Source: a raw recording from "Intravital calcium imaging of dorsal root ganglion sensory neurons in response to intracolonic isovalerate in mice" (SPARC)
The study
The authors image sensory neurons in the intact L6 dorsal root ganglion of isoflurane-anaesthetised male and female NaV1.8-GCaMP6s mice. The ganglion is exposed by laminectomy and the spine held in a stereotactic frame. Isovalerate (200 μM) is given into the colon through a rectal catheter; a separate group gets the 5-HT3 receptor antagonist alosetron 10 minutes earlier.

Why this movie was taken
It is one of many recordings collected to compare neuronal activity at baseline and after isovalerate, with or without alosetron, and to test for serotonergic signalling. This mouse is in the isovalerate group without alosetron. Grey is GCaMP6s in NaV1.8 neurons (brighter when calcium rises). Single confocal view, 432 frames, about 1 s apart, 0 to about 438 s; 1.66 µm per pixel. Lightly smoothed, gamma 0.7, one contrast for the whole movie; movement is not corrected, so tissue shifts or focus changes can alter brightness. The enema time and the protocol step covered are not recorded, so the file may be baseline, enema or later. It was not chosen for what it shows and may be uneventful.

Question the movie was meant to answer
Does the calcium signal of individual neurons change during the recording, and if so in which cells, when and how?

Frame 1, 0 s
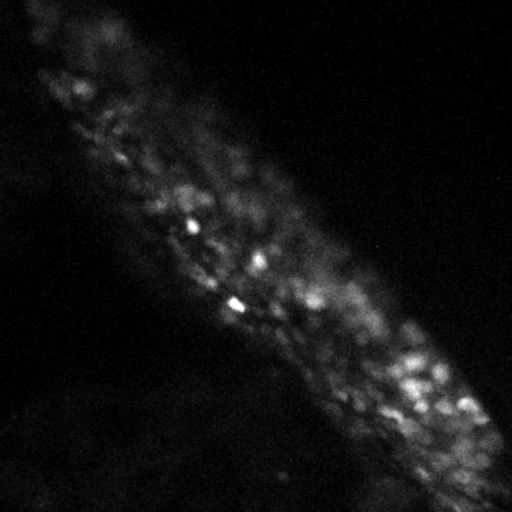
The movie shows the L6 dorsal root ganglion of a living, anaesthetised mouse, an elongated band of sensory cell bodies running diagonally between dark surroundings. Each neuron is pseudounipolar, with one axon branch reaching the periphery and the other the spinal cord. NaV1.8 marks mostly nociceptors, so GCaMP6s reports from that population and leaves other neurons, glia and vessels dark. When spikes arrive from the periphery and invade the soma, voltage-gated channels admit calcium and the cell brightens within a second or so, then fades over seconds.

L6 carries pelvic afferents from the colon, but in other tracing work these are a small minority, the rest serving skin, muscle and other viscera. Isovalerate, a bacterial metabolite, is known to make enterochromaffin cells release serotonin, which can excite nerve endings through 5-HT3 receptors. The experiment asks whether that signal reaches these somata.

At this moment most neurons sit at a dim, even level, probably resting calcium. A cluster toward one end and a few isolated, compact somata mid-ganglion are much brighter. They could be firing, holding high calcium through damage, or simply expressing more sensor or lying in focus; one frame cannot distinguish these. Streaks along one margin are probably axons or obliquely cut somata.

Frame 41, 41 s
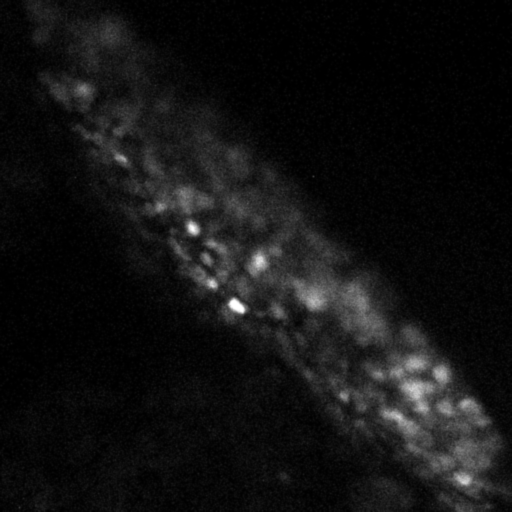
Several neurons in and near the crowded end fire one after another, each on its own schedule. The largest calcium transient belongs to a soma beside a streak-like profile: it is dim until 16 s, rises within about 3 s, peaks near 20 s, then fades to near its starting level by 41 s. The profile touching it brightens earlier, from about 11 s, so it is probably a separate cell. A short spike train, followed by calcium clearance and slow sensor decay, fits this shape. The large clustered somata nearby hold steady, so a focus shift is an unlikely cause.

A soma at the ganglion's outer edge, bright at first, dims after about 24 s, just as a second edge soma beside it jumps between 25 and 28 s; that one has faded by 41 s. A small soma on the opposite margin rises at 33-37 s. Near the far tip one soma flares at 24 s and another is brighter by 41 s.

The compact mid-ganglion somata stay bright throughout, which argues against a single brief burst and favours high sensor expression or sustained calcium. With these scattered transients and no recorded enema time, none can be assigned to isovalerate.

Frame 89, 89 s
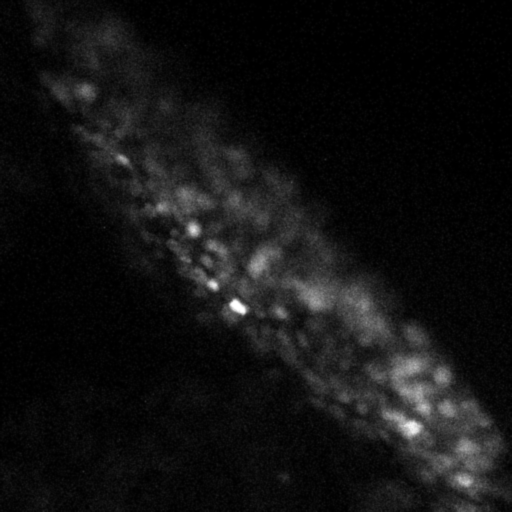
The neuron beside the streak-like profile, the one that peaked at 20 s, fires two more separate bursts. Its soma is at its resting level at 49 s, when the adjoining profile is the bright one, then jumps at 58-60 s, peaks near 62 s, recovers by about 78 s and fires again at 88-89 s. Bursts starting near 17, 58 and 88 s, with calcium cleared between them, suggest recurring drive at its peripheral ending or spontaneous firing at the soma. The large clustered somata nearby change far less.

A second neuron, closer to the ganglion's far tip, flares at about 54 s, fades by 73 s and flares again at 81 s. It is out of step with the first, so the two probably do not share a common input.

The small soma on the opposite margin fades from its previous transient by 57 s, climbs again between 70 and 73 s and then declines slowly. The fast rise and slow fall, repeated after about 37 s without matching changes around it, point to firing rather than movement through focus. An outer-edge soma also bursts at about 66-75 s. The compact mid-ganglion somata remain bright. Activity stays confined to a few cells, with no ganglion-wide response.

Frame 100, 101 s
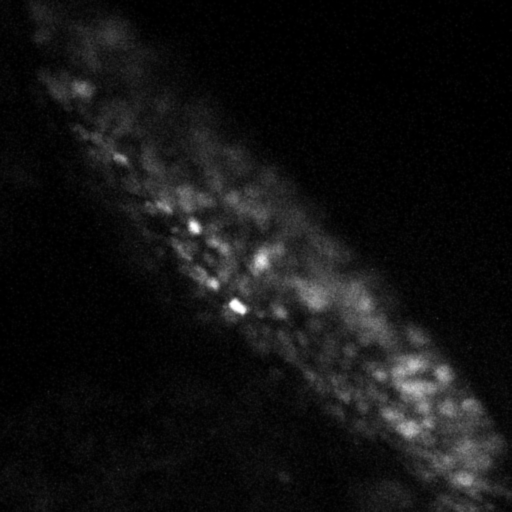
A different neuron now fires at the outer edge of the crowded end. Its soma is barely distinct from its surroundings up to 93 s, stands out by 96 s, is brightest around 97 s and has begun to fade by 99-101 s. The fast rise and slower decline fit a short spike burst followed by calcium clearance. Its immediate neighbour stays nearly steady, so a focus shift is a less likely explanation. It may be the edge soma that dimmed after 20 s, but that match is uncertain.

Meanwhile the repeatedly active neuron beside the streak-like profile stays bright to about 93 s and then declines, so its latest episode is ending as the edge cell's begins. The two probably have separate inputs or fire spontaneously.

Two mid-ganglion somata and a small soma beside the cluster look brighter at 101 s, but fine structure sharpens around them too, so tissue movement probably contributes. Activity remains sparse and cell by cell, with no recruitment across the ganglion.

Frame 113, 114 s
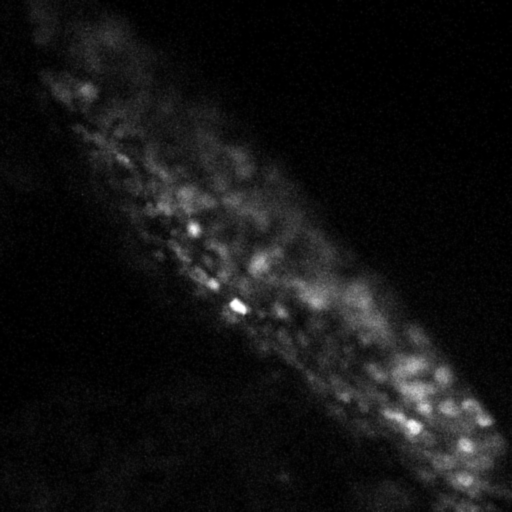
Four neurons in and near the crowded end raise their calcium within 12 s, each on its own schedule. A small soma on the margin opposite the outer edge jumps between 101 and 103 s, then fades steadily to a faint profile by about 112 s, as expected for a brief spike burst followed by clearance. It is probably the soma that fired near 35 and 70 s, so it repeats roughly every 30-35 s.

A soma nearer the far tip brightens by 110 s and stays high, suggesting continued firing or slow clearance; its two earlier transients, near 54 and 81 s, were brief. The recurrent neuron beside the streak-like profile fades until about 110-112 s, then brightens sharply by 114 s, just as an outer-edge soma lights up. This edge cell is the neighbour of the one that was active at 97 s, and stayed dim then. One near-coincidence does not show shared input.

Many neighbours stay steady, so focus alone is an unlikely cause. More cells are active, but recruitment remains local, and nothing ties it to isovalerate.

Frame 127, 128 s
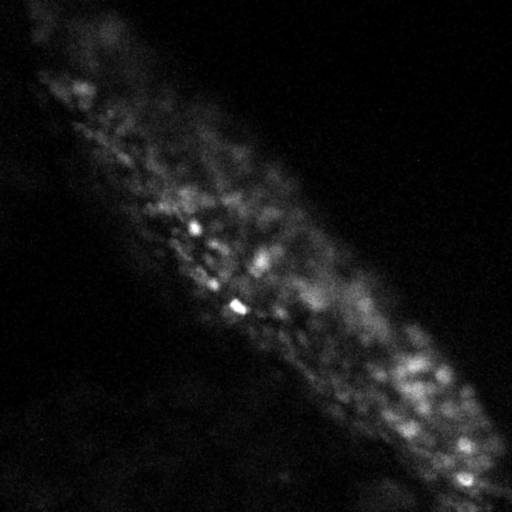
The recurrent neuron beside the streak-like profile completes another calcium transient. Its soma peaks at about 116-119 s, drops by 121 s and continues fading to 128 s, while the large clustered somata nearby hold fairly steady. A short spike train that stops, followed by calcium extrusion and buffering, would explain this; GCaMP6s's slow decay also stretches the fall. The streak dims too, but it began to brighten slightly earlier, at about 111 s, and it was bright near 45 s while this soma was at rest, so it is probably another cell rather than this neuron's axon.

The outer-edge soma stays bright through 119 s, then fades into its surroundings by 128 s. It overlaps with the recurrent neuron here, yet its previous burst, near 68 s, began about 8 s after that neuron's, so a consistent common drive is unlikely.

Toward the far tip, another soma brightens within a few seconds, peaks at 126 s and is already falling by 128 s, a brief transient of its own. The mid-ganglion somata remain bright, and no wider recruitment follows.

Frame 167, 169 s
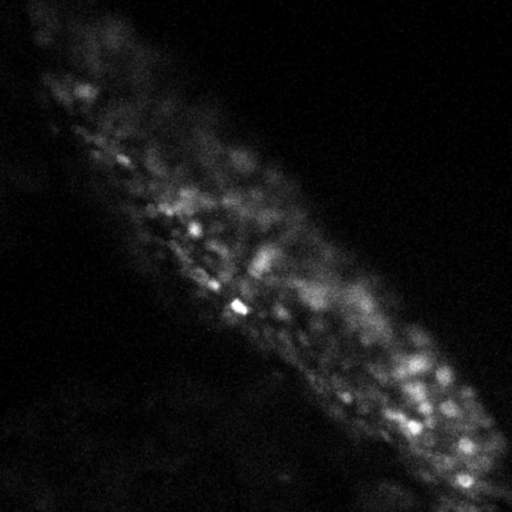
The recurrent neuron beside the streak-like profile keeps firing in bursts. Its soma is dim at 135 s, very bright at 148 s, mostly recovered by 155-162 s and bright again at 169 s, so calcium is largely cleared between episodes. The streak is prominent at 141 s, before the soma rises, which fits a separate neighbouring cell.

The small soma on the opposite margin stands out at 135 s, fades by 141 s and returns by 165-169 s. Its bursts have begun near 33, 70, 101, 131 and 164 s, about 30-37 s apart, suggesting slow rhythmic bursting, either intrinsic or from a rhythmic peripheral input. Each burst rises within seconds and fades over 10-20 s, as calcium does after firing, and the tissue itself drifts slowly without this period, so movement is an unlikely cause. A small soma touching the recurrent neuron also flashes near 132 and 165 s, on a similar rhythm.

An outer-edge soma lights up by 158-162 s and fades by 169 s, while the recurrent neuron is low, again arguing against a consistent shared drive. A far-tip soma peaks at about the same time. Most other neurons hold steady, so nothing yet resembles a ganglion-wide response to isovalerate.

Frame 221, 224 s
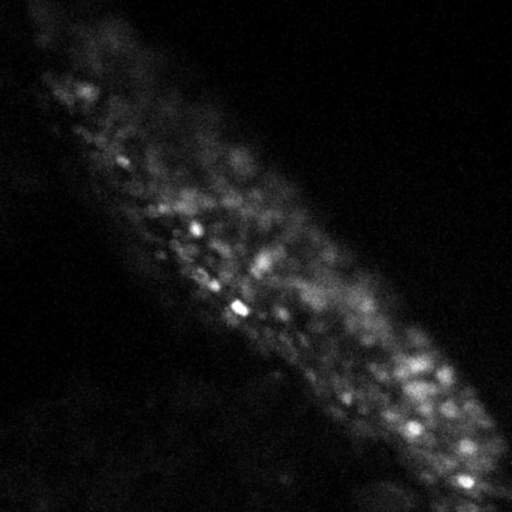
The recurrent neuron beside the streak-like profile keeps cycling, and its calcium now stays raised for longer. Its soma is lower at 178 s, bright at 187 s, low again near 200 s, then jumps by 205 s and stays high, without a full dip, to 224 s. This suggests a longer spike train or closely spaced bursts that outpace clearance; since GCaMP6s saturates at about 0.5 Hz in DRG neurons [PMC11017743], the plateau says little about the firing rate. The streak is bright at 178 and 196 s, when the soma is lower, and faint at 214-224 s, when it is high, so it is a separate cell or process.

The small soma on the opposite margin fires again from about 192 and 223 s, and a far-tip soma rises close to it each time, near 162, 190 and 216 s. The lag between the two grows from about 2 s to about 7 s, which looks more like two similar rhythms sliding past each other than one shared input.

An outer-edge soma bursts at about 180 s and again at 214 s, fading by 224 s. Most neurons stay steady, with no ganglion-wide recruitment.

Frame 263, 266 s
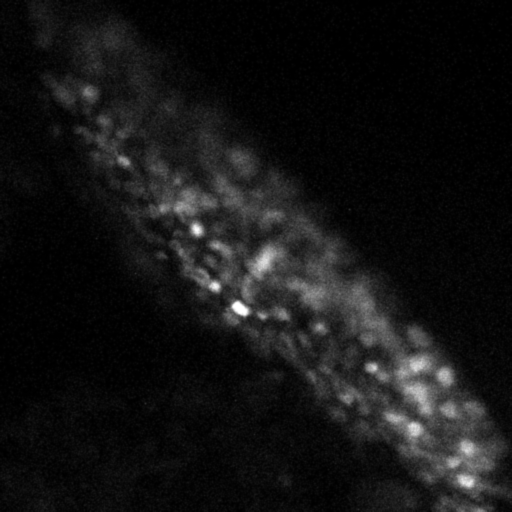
Neurons along much of the ganglion raise their calcium at the same instant, the most coordinated activity so far. Between 265 and 266 s at least ten somata brighten abruptly, including small ones beside the crowded end, others in mid-ganglion, one near the far tip and one toward the opposite end. Most had been dim and quiet since the start, and the ganglion does not shift as they light up, so firing is far likelier than focus. An onset shared within about 1-2 s by scattered cells suggests a common input, perhaps colonic distension, movement of the gut or handling. Many neurons, including the brightest mid-ganglion somata, do not join. Without an enema time, isovalerate is only one possibility.

Until then activity kept its cell-by-cell pattern. The recurrent neuron dips at 231-236 s, jumps by 238 s, peaks near 245 s and declines only partly by 252 s. The opposite-margin soma fires again from about 251 s, about 28 s after its previous burst, and the streak-like cell at about 256 s. An outer-edge soma bursts near 250 s. The large clustered somata do not follow these rhythms, so each appears to be bursting on its own.

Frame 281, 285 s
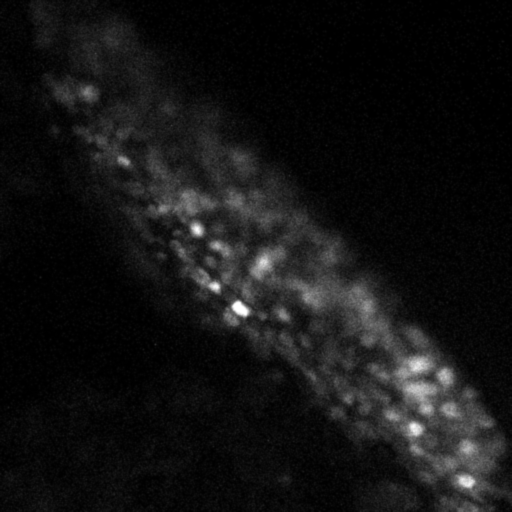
The coordinated episode sweeps in about twenty neurons and ends within seconds. Somata spread from the far tip through mid-ganglion to the opposite end peak together at 267-269 s, several reaching three to five times their resting brightness, lose half of that within about 4 s and are near rest by about 280 s. The decline fits calcium clearance plus GCaMP6s decay after one short spike burst in each cell. A brief shared input therefore fits better than sustained chemical drive, though the stimulus is unknown. Clustered firing in nerve-injured ganglia links adjacent neurons and was not seen in sham controls [PMC12140901]; the wide scatter here favours a common peripheral event over local coupling.

The recurrent neuron beside the streak-like profile, already partly raised, climbs at about 269 s, stays high to 281 s and is dropping by 285 s, so it outlasts the shared burst on its own drive. A far-tip soma also has its own episode, jumping at about 273-275 s.

Below the recurrent neuron a small elongated profile brightens between 277 and 281 s and stays bright while its neighbours change little. It may be another soma or process entering sustained activity.

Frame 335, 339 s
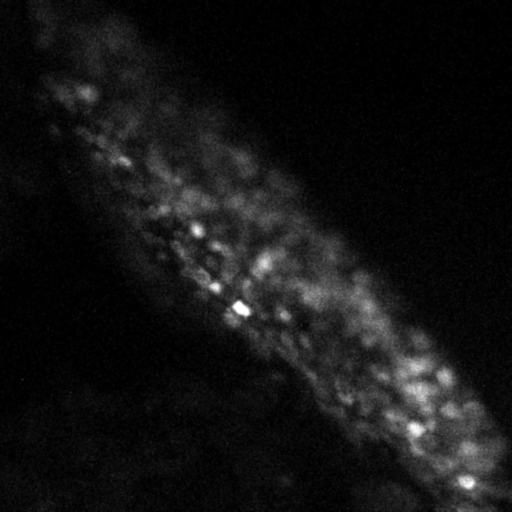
Activity returns to separate, cell-by-cell bursting after the coordinated episode near 266 s. The recurrent neuron's soma is low at 294-300 s, climbs from about 303 s, stays bright from about 308 to 321 s, dips near 333 s and brightens again by 339 s. The pattern fits repeated spike bursts with only partial calcium clearance between them; the tissue drifts too slowly and smoothly to produce these swings.

A neuron that had been quiet throughout joins in. Between the streak and the opposite margin, a rounded soma flickers at about 310 s and then fires clearly, rising at 326-328 s, peaking near 330 s and fading by 339 s, while the streak beside it follows its own rhythm.

The small opposite-margin soma fires from about 295 s and again from 324 s. The cluster looks much alike at 294 and 330 s, yet this soma is clear only in the second, which supports real firing. An outer-edge soma bursts near 288 s and 321 s but is faint at 312 s and 330 s. A small soma touching the recurrent neuron also resumes, near 305 s and 335 s.

The mid-ganglion bright somata and most other neurons hold steady. No sustained recruitment follows the shared episode, which weakens the case for a lasting chemical drive on many cells.

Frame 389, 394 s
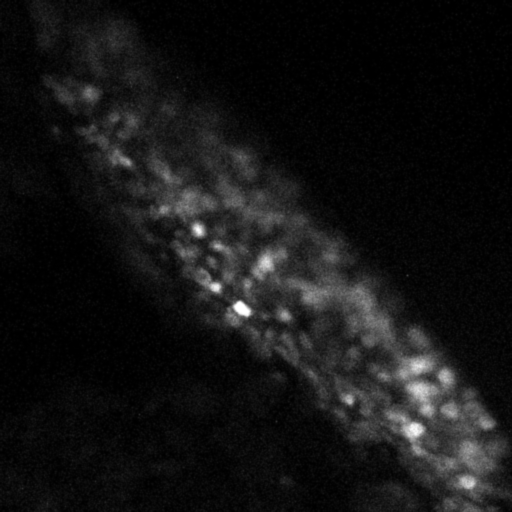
The recurrent neuron in the crowded end completes another cycle and then stays active for longer. Its soma is bright at 339-349 s, low at 358 s, then high without a dip from 367 to 385 s before easing by 394 s. The cluster sits almost identically at 358 and 394 s, yet this soma is clearly brighter in the later frame, so calcium itself has changed. The long plateau suggests sustained or closely spaced spike bursts. The newly active rounded neighbour fires again, peaking near 365 s, and keeps separate timing.

An outer-edge soma bursts briefly near 353 s, is indistinct at 376 s, then stands out by 385 s and remains raised at 394 s. Its bursts are thus about 33 s apart, like those before. The small opposite-margin soma is clear at 358 s and again at 385-394 s. It is faint at 349 s despite outlines matching 385 s, which strengthens the case for firing near its earlier interval of about 30 s.

Most other neurons, including the bright mid-ganglion somata, hold steady. Activity remains sparse and independent, with no second coordinated episode.

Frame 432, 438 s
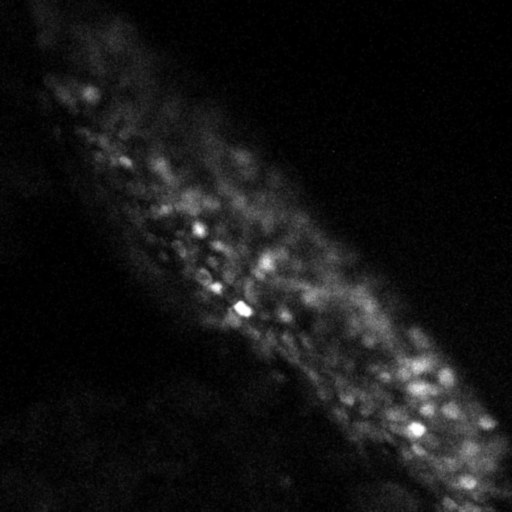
The recording ends with a few neurons still firing on separate schedules and no ganglion-wide response, but some of them are more continuously active than at the start. The recurrent neuron, silent between short bursts early on, now eases only slightly near 394-396 s and 409-417 s and is bright again from 424 s, suggesting near-continuous firing without full recovery. Its rounded neighbour, silent for the first 300 s, gives its strongest burst at about 413 s.

The outer-edge soma dims by 401 s, is lost in its surroundings from 409 to 431 s, then is distinct again at 438 s while its neighbours barely change, so a new spike burst is the likely cause. A far-tip soma is bright from 405 to about 417 s and has faded by 431 s, its calcium probably being cleared as firing stops. The small opposite-margin soma weakens at 401 s and 417 s with only partial recoveries between, so it too now fires without returning to rest.

The mid-ganglion somata have stayed bright throughout, favouring high sensor expression or chronically raised calcium; the brightest is at the display's limit, so changes in it could be hidden. Only the brief episode near 266 s suggested shared input, and without an enema time it cannot be tied to isovalerate or serotonin.

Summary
The L6 ganglion holds cell bodies of sensory neurons serving colon, skin, muscle and other viscera. In the NaV1.8 population, GCaMP6s reports calcium entering the soma during spiking; slower fading reflects calcium clearance plus sensor decay. Here a minority of neurons, many in the crowded end, burst repeatedly, often about every 30 s and each with its own timing. The recurrent neuron gave separate bursts from about 17, 58, 88, 113 and 144 s, then longer ones, and was almost continuously raised after 363 s. Its streak-like neighbour, a small opposite-margin soma and an outer-edge soma (bursts near 30, 68, 116, 160, 180, 214, 250, 288, 320, 353, 388 and 438 s) kept separate schedules; a second edge soma was active mainly before 125 s. At 265-269 s about twenty scattered, mostly quiet neurons along the ganglion fired together and were near rest by about 280 s. Compact mid-ganglion somata stayed bright, and many neurons changed little. No sustained ganglion-wide response appeared.

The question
Yes for individual neurons; no for the cause. The recurrent neuron, its neighbours, the edge, opposite-margin and far-tip somata all show calcium transients with fast rises and slow falls while adjacent somata hold steady, and the tissue's slow drift has no matching rhythm. One neuron, silent for 300 s, fires strongly near 330, 365 and 413 s. The 265-280 s episode is the clearest shared event, far more synchronous than any other moment. Without the enema time, the movie cannot show whether isovalerate or serotonin caused any of this, or which cells innervate the colon. A recording from another mouse given alosetron also contains repeated bursts and a smaller shared episode, so neither feature alone identifies 5-HT3 signalling.

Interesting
1. Several neurons cycle roughly every 30 s with unrelated phases, and the recurrent one moves from brief bursts to near-continuous activity. Intrinsic or ectopic bursting fits the scattered phases; rhythmic visceral input, such as colonic or bladder contraction, remains possible. I am confident the rhythm is neuronal, not of its source. Simultaneous colonic and bladder pressure recording, then local anaesthetic on the spinal nerve, would separate these; in other work nerve lidocaine silenced firing arriving from the periphery [PMC11017743].

2. About twenty scattered neurons fire together at 265-269 s, then decay with a half-time of about 4 s. A brief shared peripheral input, such as distension or handling, is the best guess. Clustered firing in injured ganglia involves adjacent cells and was absent in sham controls [PMC12140901], and glial coupling grows in colonic inflammation [PMC4602093], so local coupling is less likely here. Confidence is high that it is real, low on cause. Time-stamped stimuli, retrograde colonic tracing and gap-junction blockers would test it.

3. Compact mid-ganglion somata remain bright for 438 s. They may express more sensor, or hold high calcium after surgical damage or through continuous firing. The brightest is at the display's limit, so changes in it could be hidden. A calcium-independent co-label, a viability dye and local spike block would distinguish these.

